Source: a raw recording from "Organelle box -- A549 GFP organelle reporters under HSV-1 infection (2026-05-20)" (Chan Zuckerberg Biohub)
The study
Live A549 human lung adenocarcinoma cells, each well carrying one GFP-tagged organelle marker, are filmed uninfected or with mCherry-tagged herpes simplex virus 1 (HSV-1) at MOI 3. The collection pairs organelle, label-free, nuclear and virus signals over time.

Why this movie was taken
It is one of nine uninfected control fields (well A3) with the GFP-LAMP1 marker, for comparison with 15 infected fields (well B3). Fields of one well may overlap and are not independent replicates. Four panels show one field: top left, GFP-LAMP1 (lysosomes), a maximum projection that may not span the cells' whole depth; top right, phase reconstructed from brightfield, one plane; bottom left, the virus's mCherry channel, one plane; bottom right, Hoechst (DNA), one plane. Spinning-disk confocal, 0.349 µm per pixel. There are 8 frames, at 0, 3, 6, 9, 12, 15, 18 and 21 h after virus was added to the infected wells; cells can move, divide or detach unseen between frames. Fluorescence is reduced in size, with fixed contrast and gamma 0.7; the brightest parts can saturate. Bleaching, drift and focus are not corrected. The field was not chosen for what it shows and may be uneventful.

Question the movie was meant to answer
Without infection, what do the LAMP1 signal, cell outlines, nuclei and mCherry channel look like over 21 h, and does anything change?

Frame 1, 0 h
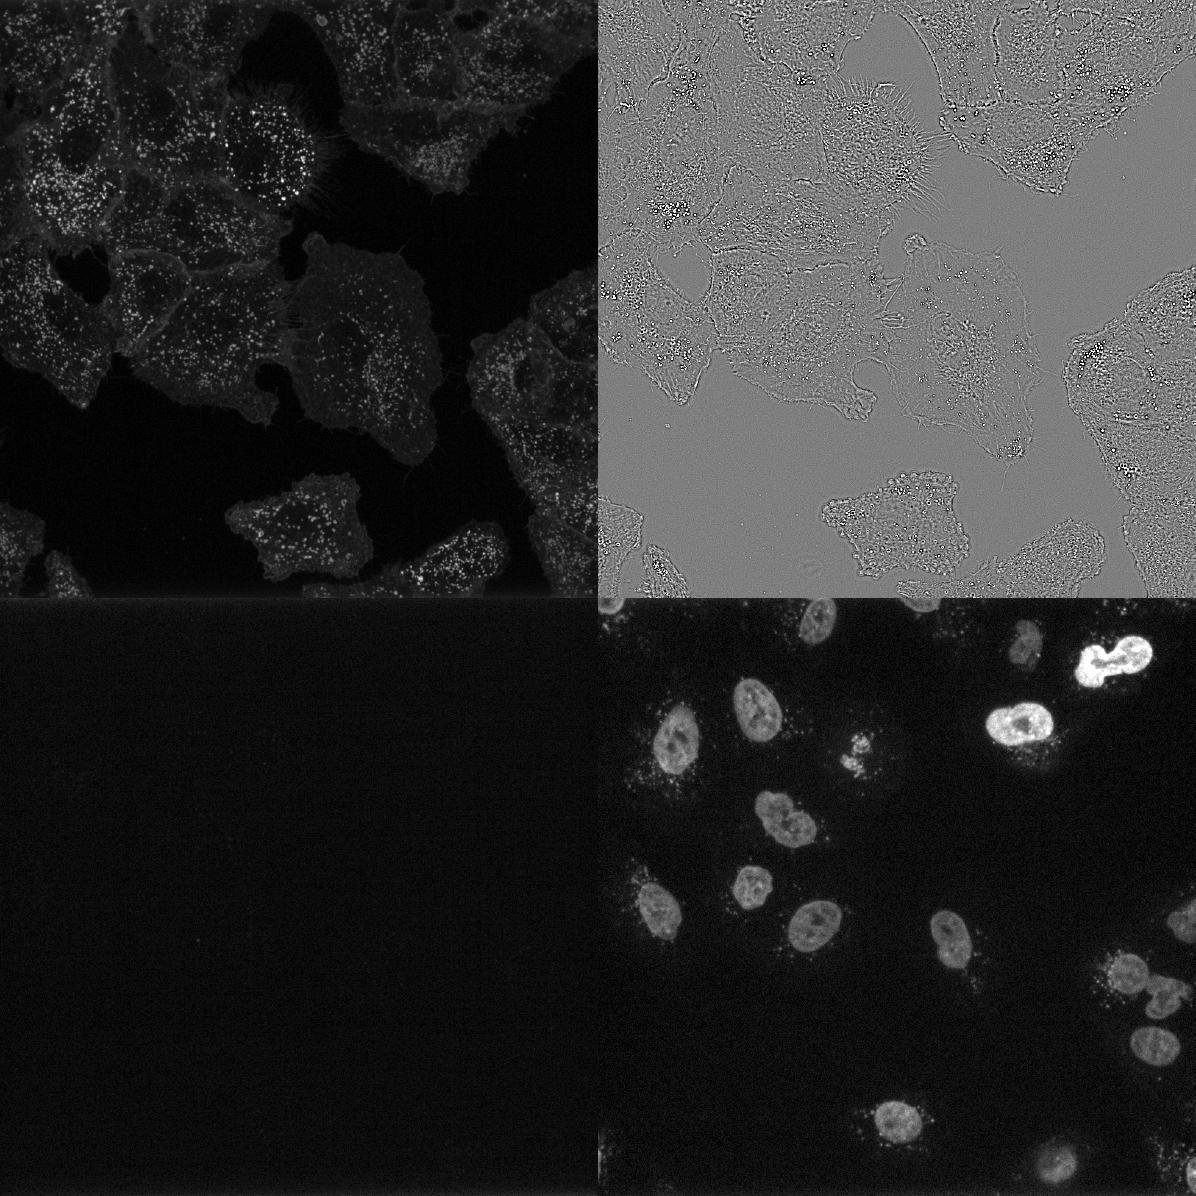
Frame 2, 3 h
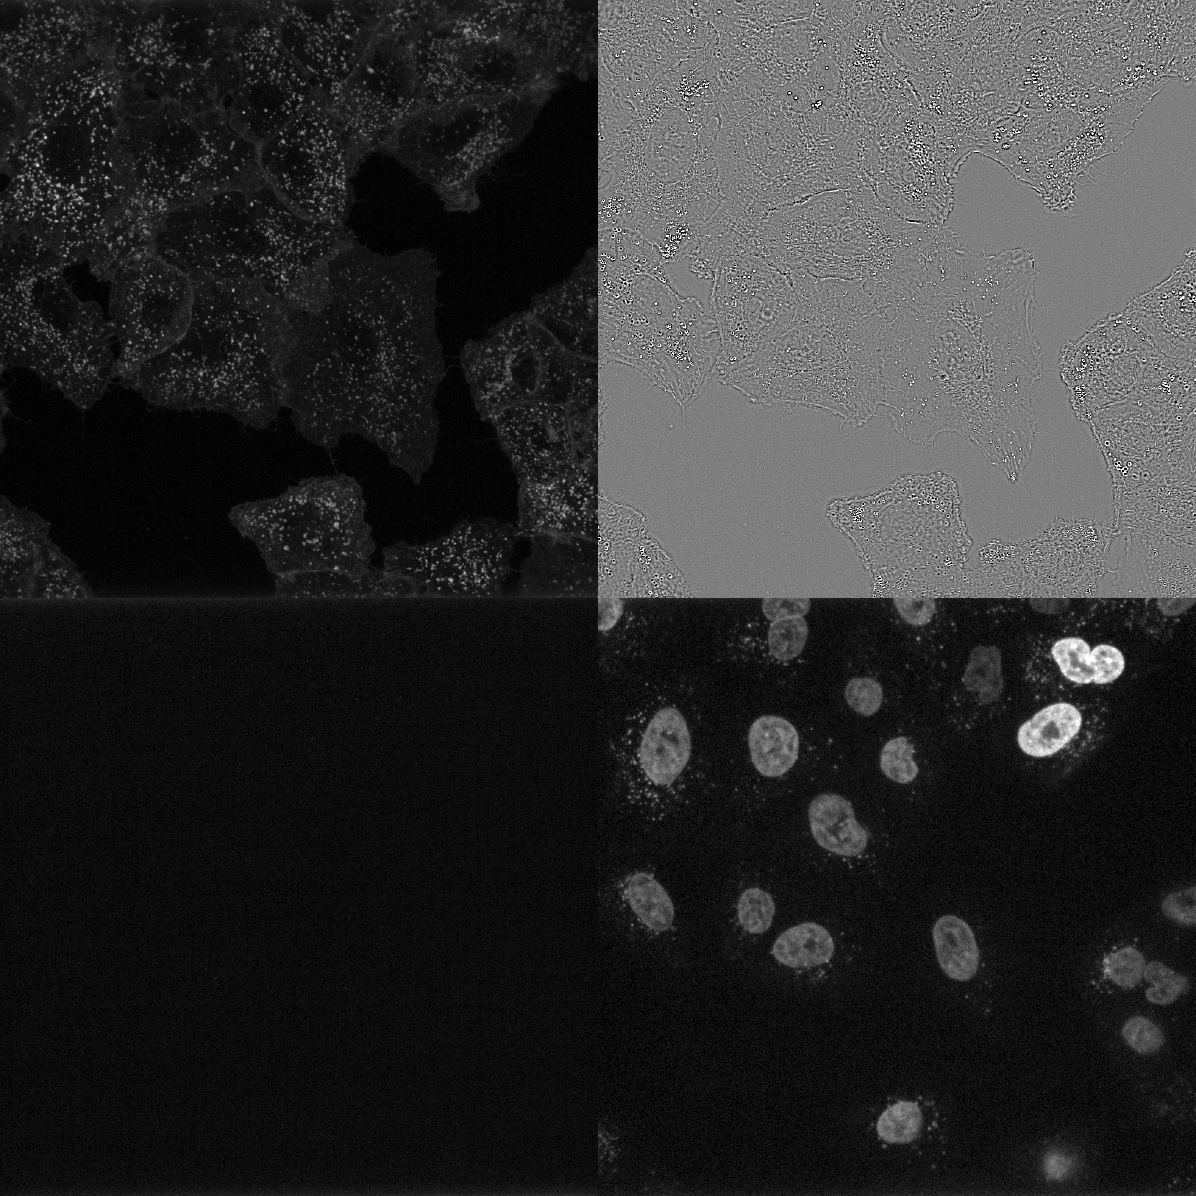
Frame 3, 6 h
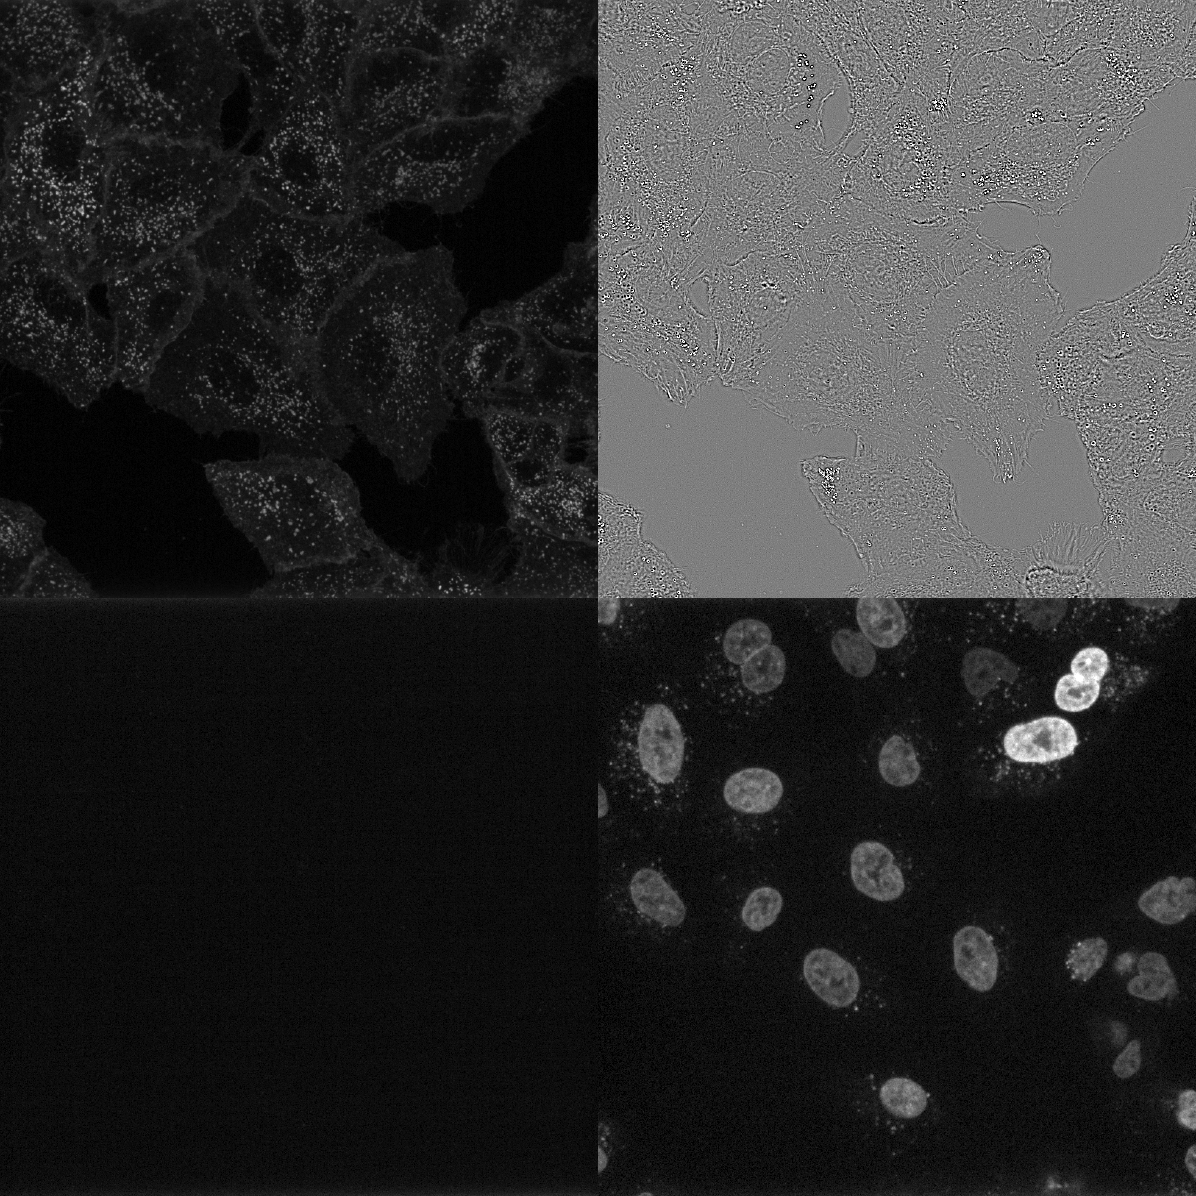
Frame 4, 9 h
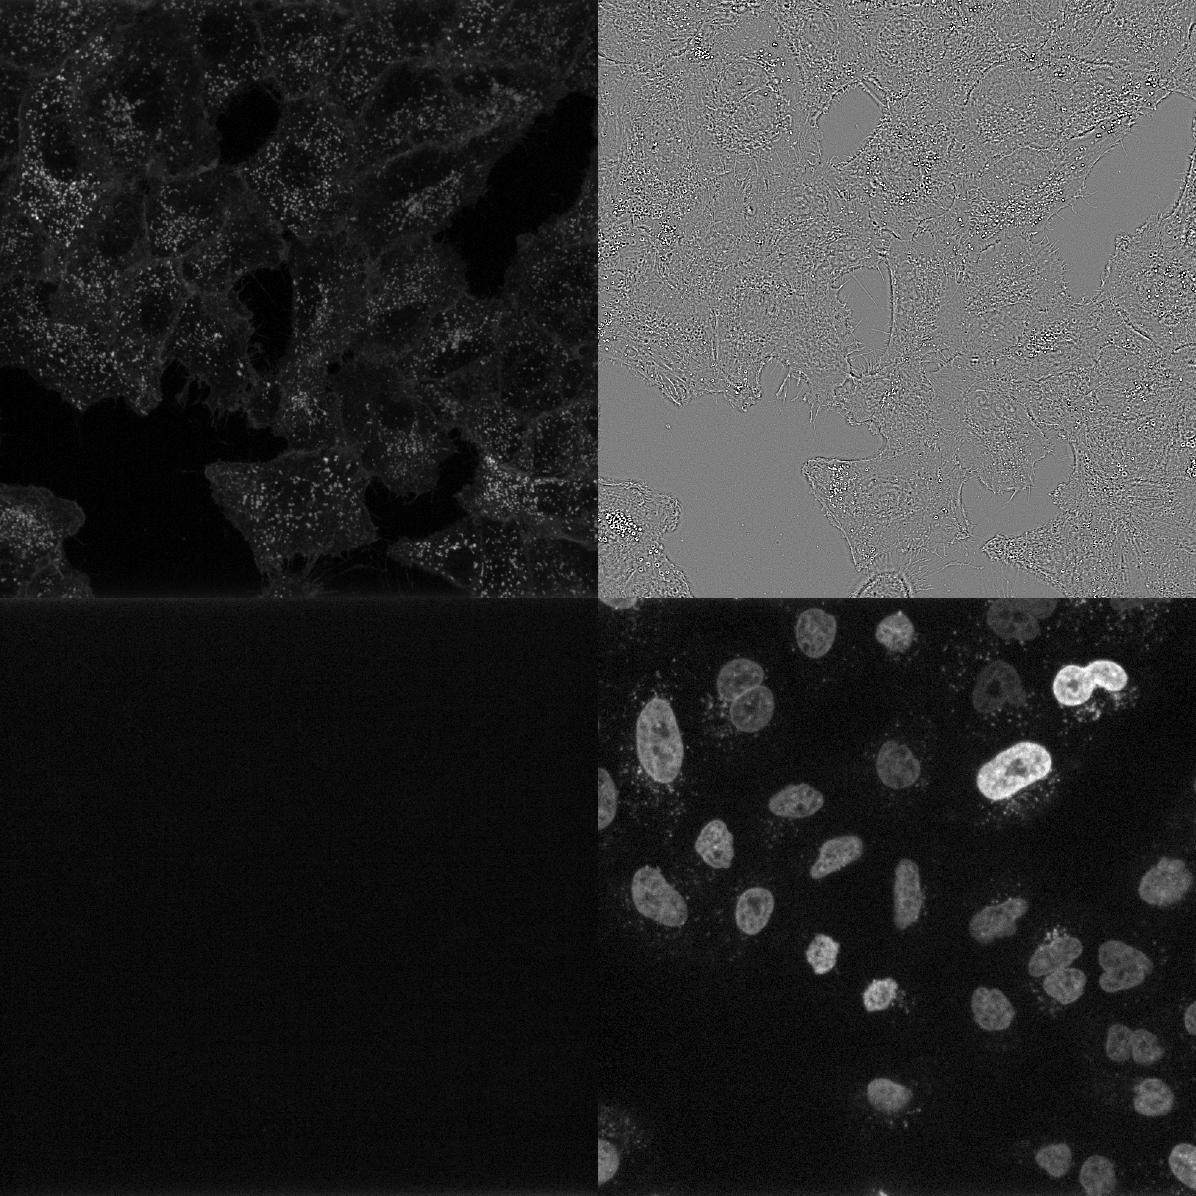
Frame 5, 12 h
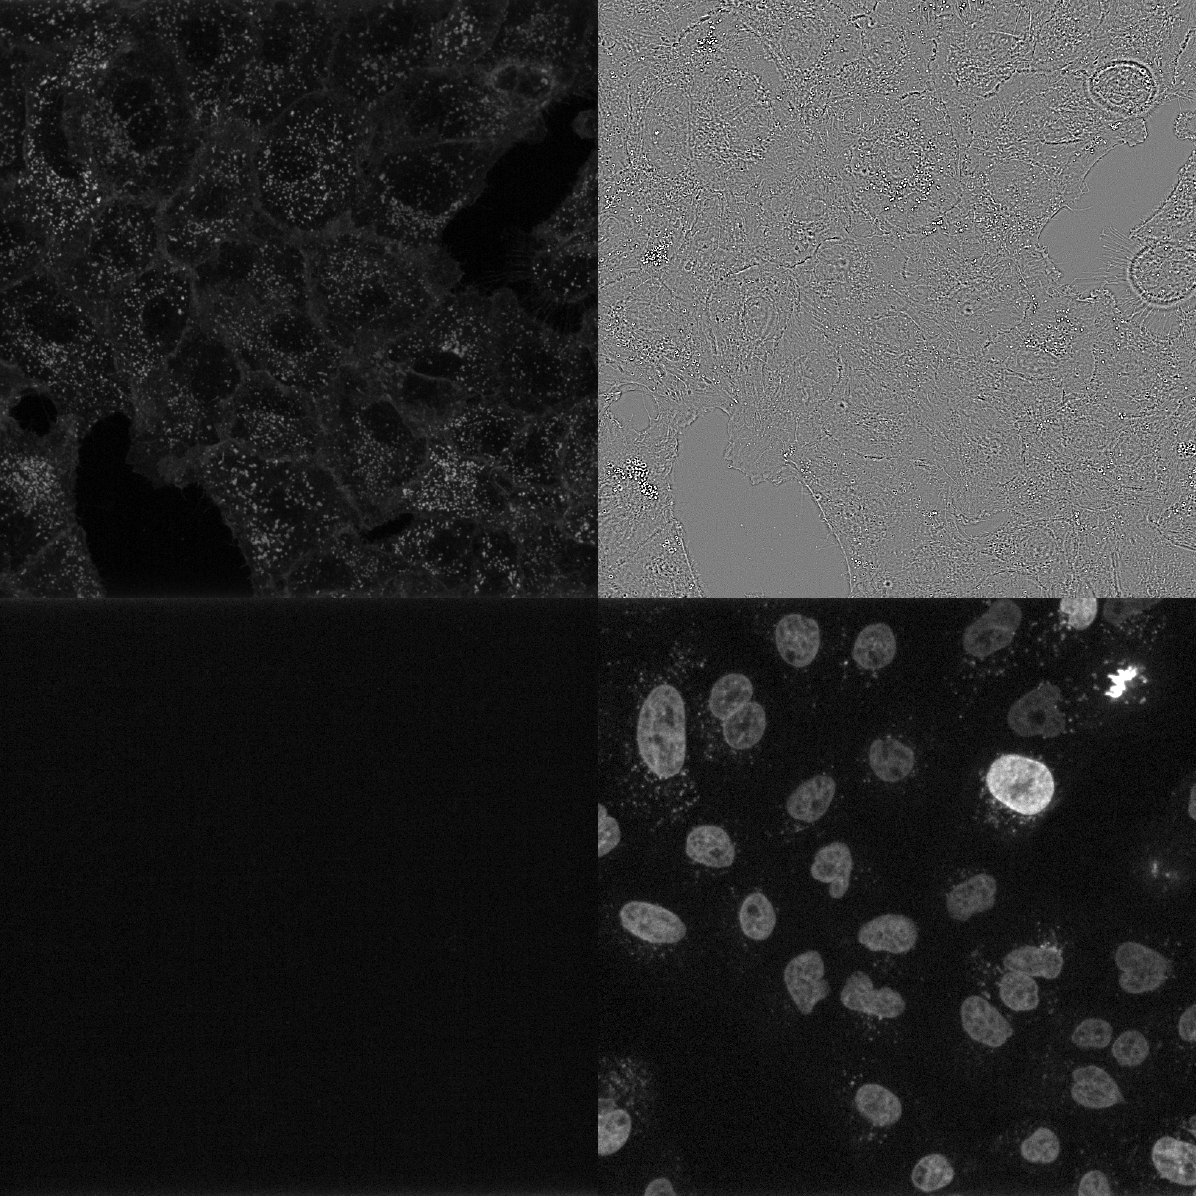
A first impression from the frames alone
Intense Hoechst staining behaves as a clonal trait, and its two carriers divide almost together. Two adjacent cells hold far brighter nuclei than the rest of the field from 0 h. One is in mitosis at 12 h and the other is a large round interphase nucleus then. Both have become pairs by 15 h, and all four daughters stay intense to 21 h. Adjacency plus near-synchronous division suggests the two founders are sisters, so the state may already have passed through an earlier division. The nuclei are only modestly larger in plane, and my notes record more dye in nearby lysosomes too. Weak dye export (ABCG2 is known to export Hoechst in A549) or another uptake trait therefore fits better than extra DNA alone. That the founders are sisters and that export is the cause are both inferences.

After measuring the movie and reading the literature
Bright DNA-dye cells have bright daughters
Two uninfected lung cancer cells that began with unusually strong DNA staining divided within about three hours of each other and all four daughters stayed bright; brightness also matched in 18 of 18 scoreable recent daughter pairs to within about 1.4-fold, most simply because cells share out dye they had already taken up, though the cause was not tested.

Cause first: nothing here tests it. There is no washout, inhibitor, re-stain or DNA content, and Hoechst is one plane.

What is seen holds. In uninfected field A3_5 two neighbouring nuclei begin at 3.0 and 2.3 times the median Hoechst density. One is in mitosis at 12 h and the other has just divided by 15 h. Four of four daughters stay 2.4-3.5 times brighter at 15 and 21 h. A very dim nucleus beside them argues against local lighting or dye access.

Matching sisters are general in these four control fields. All 18 scoreable recent pairs agree within 1.34-fold, with an intraclass correlation of 0.96 against about zero for neighbours, and 0.94 without the two bright pairs. In eight of eight families mother predicts daughters, dim ones included. Pairs were picked by eye, and all fields are from one well.

The first reader read this as an inherited trait, probably weak export. Inherited dye is simpler. In a follow-up test on 500 non-dividing steps, dye per nucleus over 21 h was 0.99 of its start (0.86-1.19), while the population mean fell to 0.49-0.63 as cells multiplied. The bright lineage's total stayed at 0.92-1.13. That is how a retained load, split at each division, would behave.

Some measurements go the other way. In the main field the same test gave 0.69 and the fields ranged to 1.37; single tracks scattered widely. Density in non-dividing nuclei fell to 0.72. Field totals rose 46% in A3_5 and 28% in A3_8. Six of eight daughter sums exceeded the mother's. Conservation at division alone also fits DNA content. I therefore put carried-over dye at 65%, not higher.

Why the founders began bright is open. Extra DNA may contribute, but density is raised even in daughters with near-normal area, so DNA alone is unlikely. Different uptake or export before filming is plausible. The note of more dye in nearby lysosomes is not supported in 12 of 12 field-times. The founders may be sisters, but their birth was not filmed and dividing within 3 h is weak evidence.

The nearest paper I opened, PMC5113006, shows A549 Hoechst staining depends on ABCG2 activity and DNA content, and that single-cell clones regenerate both staining classes within 30 days. PMC6123973 already sums daughters' Hoechst to recover a mother's content. What is left as new is a lineage view of an expected behaviour. Its use is a caution: Hoechst brightness in these control fields may reflect loading and division history as well as DNA. Deciding test: wash out and re-stain daughters with and without an ABCG2 inhibitor, then fix and measure DNA.

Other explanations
1. Heritable weak efflux (ABCG2) or uptake trait acting throughout: about 20%. For: Hoechst efflux varies in A549 (PMC5113006). Against: flat lineage total, no proportional rise in perinuclear dye. Inhibitor not tested. It could have set the load before 0 h, and dye redistributing between cells with unequal pumps would look similar.
2. Extra DNA alone: about 10%; contributor about 35%. For: large nuclei, lobed daughters, conservation at division. Against: density 2.8-3.5x in four of four daughters at 15 h at 1.2-1.4x area; density should not rise if nuclear volume scales with DNA. Not tested: DNA content through z.
3. G2 or mitotic condensation: rejected for the long-lived state; brightness spans 0-21 h. It adds noise to freshly divided pairs.
4. Damaged cells: unlikely; two of two founders divide and four of four daughters persist to 21 h.
5. Illumination, focus or sheet-edge dye access: rejected locally by the adjacent dim nucleus; nuclear height and single-plane sampling remain sources of error.
6. Founders are sisters: about 55%. Their birth was not filmed. Given roughly doubled counts in 21 h, two unrelated cells would divide within 3 h of each other about a quarter of the time (rough inference), so synchrony is weak evidence.

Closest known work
Nearest: PMC5113006 (opened). A549 Hoechst staining is continuous and set by ABCG2 activity and DNA content; clones from single sorted cells contain both SP and NSP after 30 days. Same: cell line, unequal Hoechst. Differs: cytometry and modelling, no mother-to-daughter imaging in passages read. It argues against a permanent clonal trait.
PMC6123973 (opened): live Hoechst in H322 cells; a dividing cell's ploidy is obtained by summing its daughters' dye; warns of cell-type efflux. Differs: reads dye as DNA content.
PMC6418128 (opened): sister and mother-daughter correlation of transcription in mouse ES cells, with molecule partitioning behind early similarity. Different molecule.
PMC2234429 (opened): A549 sorted by Hoechst; no lineage.
PMC11468280 (opened): my search words had no match.
PMC1977212 (abstract only): Hoechst stays bound, redistributing with half-life over 2 h.
Left as new: only the lineage-resolved demonstration in this A549 set, a small and expected addition.

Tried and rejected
Saturation, focus, edge and illumination do not account for the founders. Perinuclear Hoechst or LAMP1 puncta: no consistent relation with nuclear dye. Median perinuclear ring: too coarse at these grey levels. Metaphase intensity: clipped. One pair of 19 dropped for merged segmentation. Ploidy not measurable from one plane. No full mitosis count, so synchrony chance is rough. Hoechst is single-plane, not projected or averaged; projection affects only GFP. Display gamma, clipping and downsizing could distort absolute ratios but cannot create matching sisters; choosing pairs by eye could inflate the match.

